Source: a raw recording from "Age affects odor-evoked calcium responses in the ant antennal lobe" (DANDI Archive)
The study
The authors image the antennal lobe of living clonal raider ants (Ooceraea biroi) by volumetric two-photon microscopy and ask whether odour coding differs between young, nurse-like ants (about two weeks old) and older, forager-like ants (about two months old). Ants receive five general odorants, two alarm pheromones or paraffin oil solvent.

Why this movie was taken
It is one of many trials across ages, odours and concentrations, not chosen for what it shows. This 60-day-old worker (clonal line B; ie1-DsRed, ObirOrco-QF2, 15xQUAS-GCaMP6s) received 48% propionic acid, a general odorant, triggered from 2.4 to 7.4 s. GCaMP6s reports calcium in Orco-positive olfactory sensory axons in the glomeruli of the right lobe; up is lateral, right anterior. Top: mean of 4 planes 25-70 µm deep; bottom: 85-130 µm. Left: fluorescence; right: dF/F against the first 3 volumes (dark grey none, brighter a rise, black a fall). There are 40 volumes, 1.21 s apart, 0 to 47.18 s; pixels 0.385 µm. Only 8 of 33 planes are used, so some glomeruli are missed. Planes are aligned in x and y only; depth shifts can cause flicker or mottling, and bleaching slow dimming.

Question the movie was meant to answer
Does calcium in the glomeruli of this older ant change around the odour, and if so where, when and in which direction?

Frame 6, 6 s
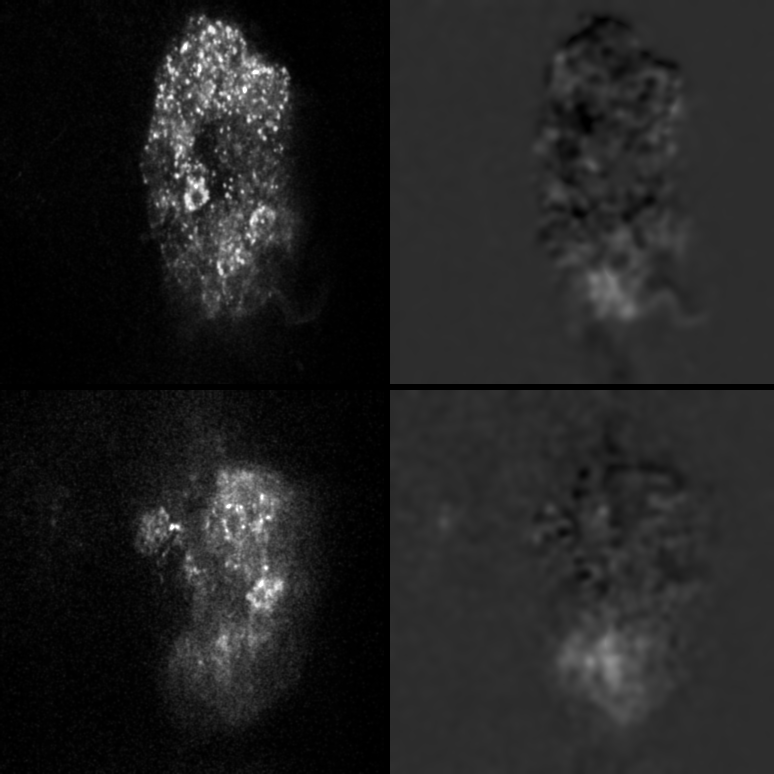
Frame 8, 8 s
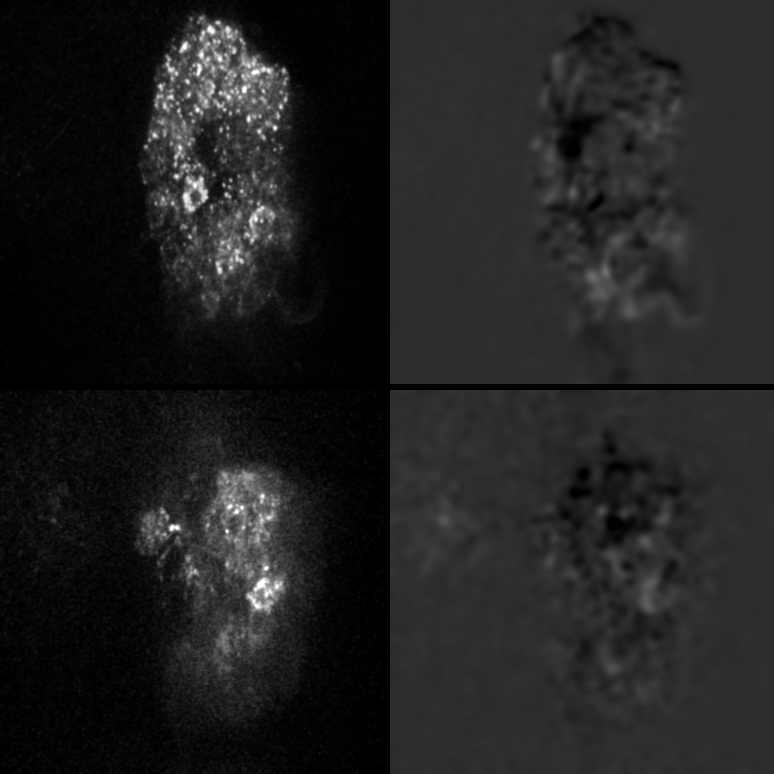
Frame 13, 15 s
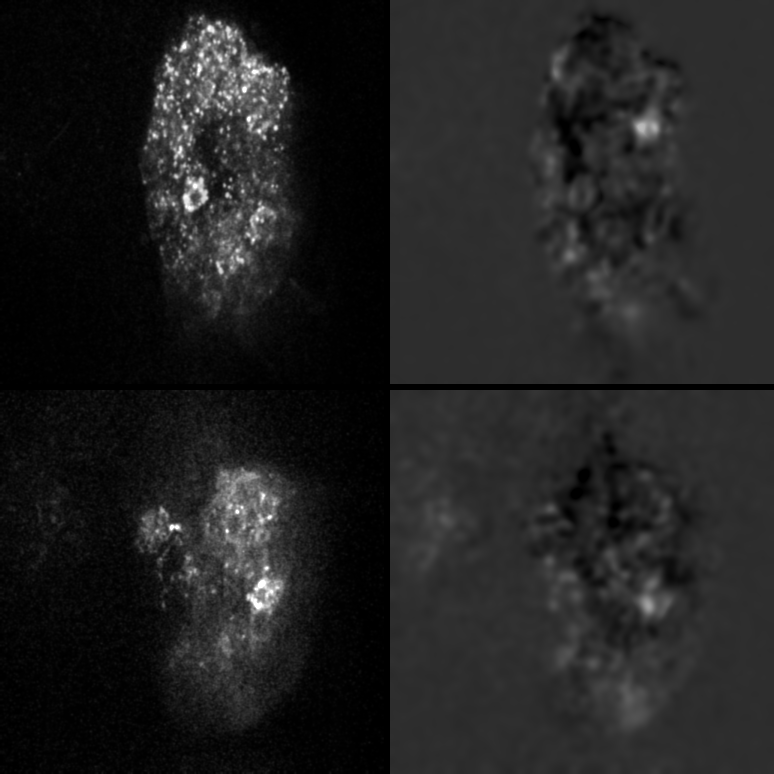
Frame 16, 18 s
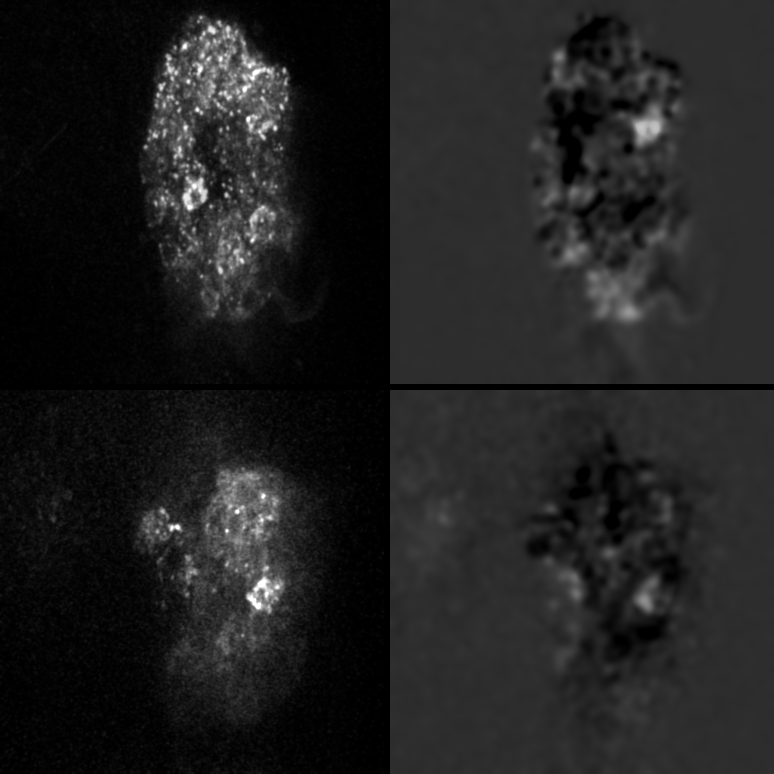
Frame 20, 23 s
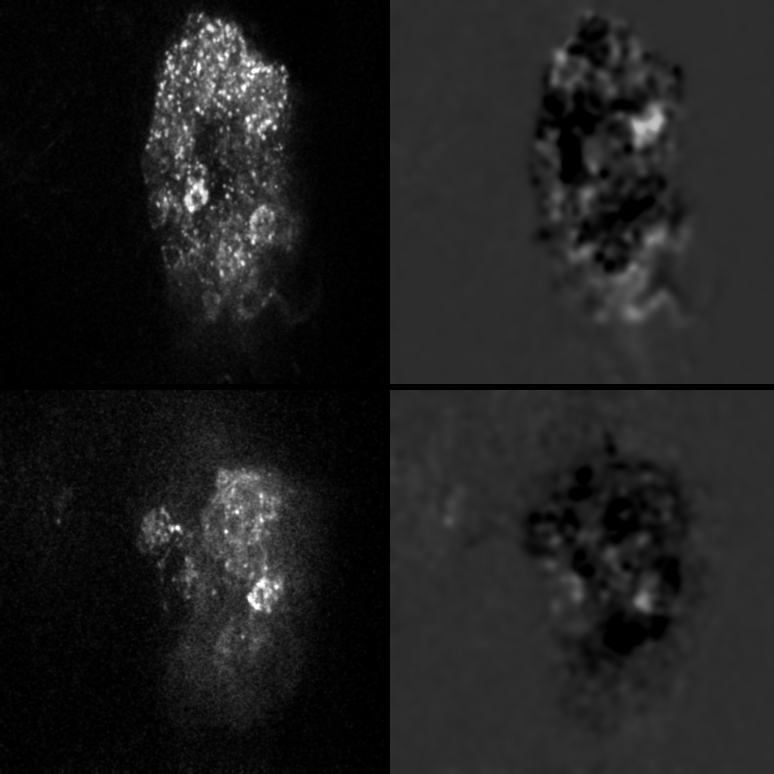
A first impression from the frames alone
Fine processes outside the lobe rise around the odour and decay over about 10 s. Seen: spots appear at about 6 s while odour is on. The surrounding dim tissue follows, peaks after odour at about 11 s, and is nearly back to rest by 21 to 23 s. It is the only rise and single decay near the odour in this movie, and it does not follow the later swings of the lobe (18, 23, 29, 35 s). The summary reports similar rises in five other trials of several odours. Inference: calcium in fine neurites of unknown type, perhaps driver expression outside the sensory axons, or a general arousal or airflow response. Movement into focus and low baseline fluorescence, which inflates dF/F, remain rivals.

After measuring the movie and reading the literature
Nerve-like threads outside the smell centre light up
In ants whose calcium sensor is described as restricted to smell-sensing nerve cells, faint spots and threads about 35 micrometres behind the smell centre brightened around the odour, more than background, in four of six recordings, and in one recording such threads also lit up together 36 seconds after the odour ended, so they are probably active nerve fibres of unknown identity and not an odour-specific signal.

The limits come first. Depth alignment across all 33 planes, a calcium-insensitive channel and solvent trials are needed and could not be run here. A repeat of the same odour in the same ant gave no rise above control tissue.

The sensor is driven by an Orco promoter and described as specific to olfactory sensory neurons, so nothing active is expected well behind the antennal lobe. The first reader saw dim spots and streaks there that brighten around the odour. They are real. In the main movie the region rises 80% over its subtracted baseline, with onset at 7.3 s, peak at 10.9 s and rest by about 25-28 s, while tissue between it and the lobe stays flat. Two details fail. The deep lobe also rises, one volume earlier, and the spots brighten again late in the recording, partly as different spots.

With a fixed region the largest rise falls at 4.8-8.5 s in all six movies. Control tiles do so too often (11 of 30), however, so I count only movies where the region beats every control: four of six, covering propionic acid, isopropanol and ethylpyrazine.

Other ants show what the structure may be. In rec_16037629 beaded branches appear with the odour beside a steady bright body. Yet a nearby spot shifts about 4 um and snaps back at that very moment, so movement is not excluded there. The best evidence is the event without odour in rec_16037662. At 43.6 s, 36 s after the odour ended, several separated beads light up within one volume while the landmark spot and bright body do not move. That is one event in one of six movies. Against it, bead brightness over that whole recording correlates with the spot's position (r = -0.56).

Calcium in neurites is therefore the likeliest reading, at about 0.7 for these movies and 0.6 for the main one. The link with the stimulus is not odour-specific; airflow, movement or arousal remain untested. Averaging four planes 15 um apart could turn depth drift into a rise, and low baseline exaggerates dF/F.

Identity is inferred. The nearest paper I opened, on larvae of the same line, reports reporter expression in Orco-negative cells and labelled mouthpart axons reaching the brain. Leaky expression or mouthpart input are both plausible. What is left as new is activity of such processes beside the adult lobe. The source paper analyses only the lobe in the text I read; its figures and the line's original description could not be seen. The result is modest: a probable unplanned neural signal and a caution about the line's specificity.

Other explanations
1. Depth or local tissue motion bringing fixed fibres into focus: about 0.25 as main cause in the main movie. For: in rec_16037629 the persistent spot moves 161 to 172 px (about 4 um) over f1-4 and snaps back 10 px at f4>5, exactly when beads light up; in rec_16037662 it drifts 163 to 172 over f1-6 and bead brightness correlates with its position, r = -0.56; in rec_16043338 the lobe step is lowest of the movie (0.73, f3>4) just before the rise; in the main movie early and late spots differ. Against: the event at f37 in rec_16037662 with no displacement; diffuse surround rising too in main.
2. Light scattered from the responding lobe or a general background rise: about 0.1 overall, and sufficient for rec_16043470 and rec_16037662's odour period, where control tiles match the region. Against, in main: flat tissue between.
3. Odour-specific olfactory axons outside the lobe: about 0.1. Against: seen with propionic acid, isopropanol and ethylpyrazine; failed on repeat of the same odour in the same ant; an event without odour.
4. Non-neuronal cells: about 0.1. Against: beaded branching shape, onset within one volume.
5. Airflow or valve mechanosensation: not separable from arousal without solvent trials; cannot explain 43.6 s.

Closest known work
PMC13692247 (opened), nearest known: the Orco-GCaMP6s ant line in larvae. Same: reports GCaMP-positive, Orco-negative cells as off-target or leaky, and labelled mouthpart axons running via the suboesophageal ganglion to the deutocerebrum. Differs: larvae, static anatomy. What is left as new: activity in processes beside the adult lobe, in part without odour.
PMC11265976 (opened): same recordings; only the lobe analysed.
PMC9917304 (search result only, not opened): pan-neuronal GCaMP6f in honey bee with odour responses in the antennal lobe and other regions; responses outside the lobe are expected with that driver.
PMC13733831 (opened, about 2,000 characters available): spontaneous activity in developing ant olfactory neurons; no match for processes outside the lobe.
PMC3825135 (search result only): octopamine in the bee lobe; a lead for arousal, not a test.

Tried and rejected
'6 of 6 odour-locked' was dropped: control tiles hit the same window in 11 of 30 and match the region in 2 movies. Steady lobe texture as proof of no motion was weakened: a local spot in rec_16037629 moves about 4 um at onset although the lobe step there is 0.92. Repeated frames (none). Pattern matching across epochs and movies did not discriminate: quiet epochs correlated as well (0.64, 0.72) as active ones (0.70, 0.72); main versus rec_16043338 0.34, null 0.17. Background subtraction fails in dim rec_16036705 (net baseline about 2.6), so raw values are used (22.1 to 28.7). The second bright body in rec_16037662 loses about 50%, so only the compact body serves as reference. In rec_16037662 the broad subtracted ROI never passes 3 SD at the odour, and in rec_16043470 a 25% rise persists without decay. Projection: each panel averages 4 planes 15 um apart; this could turn fibres moving into a sampled plane into a rise, but could not by itself create the simultaneous beads with unmoved landmarks.

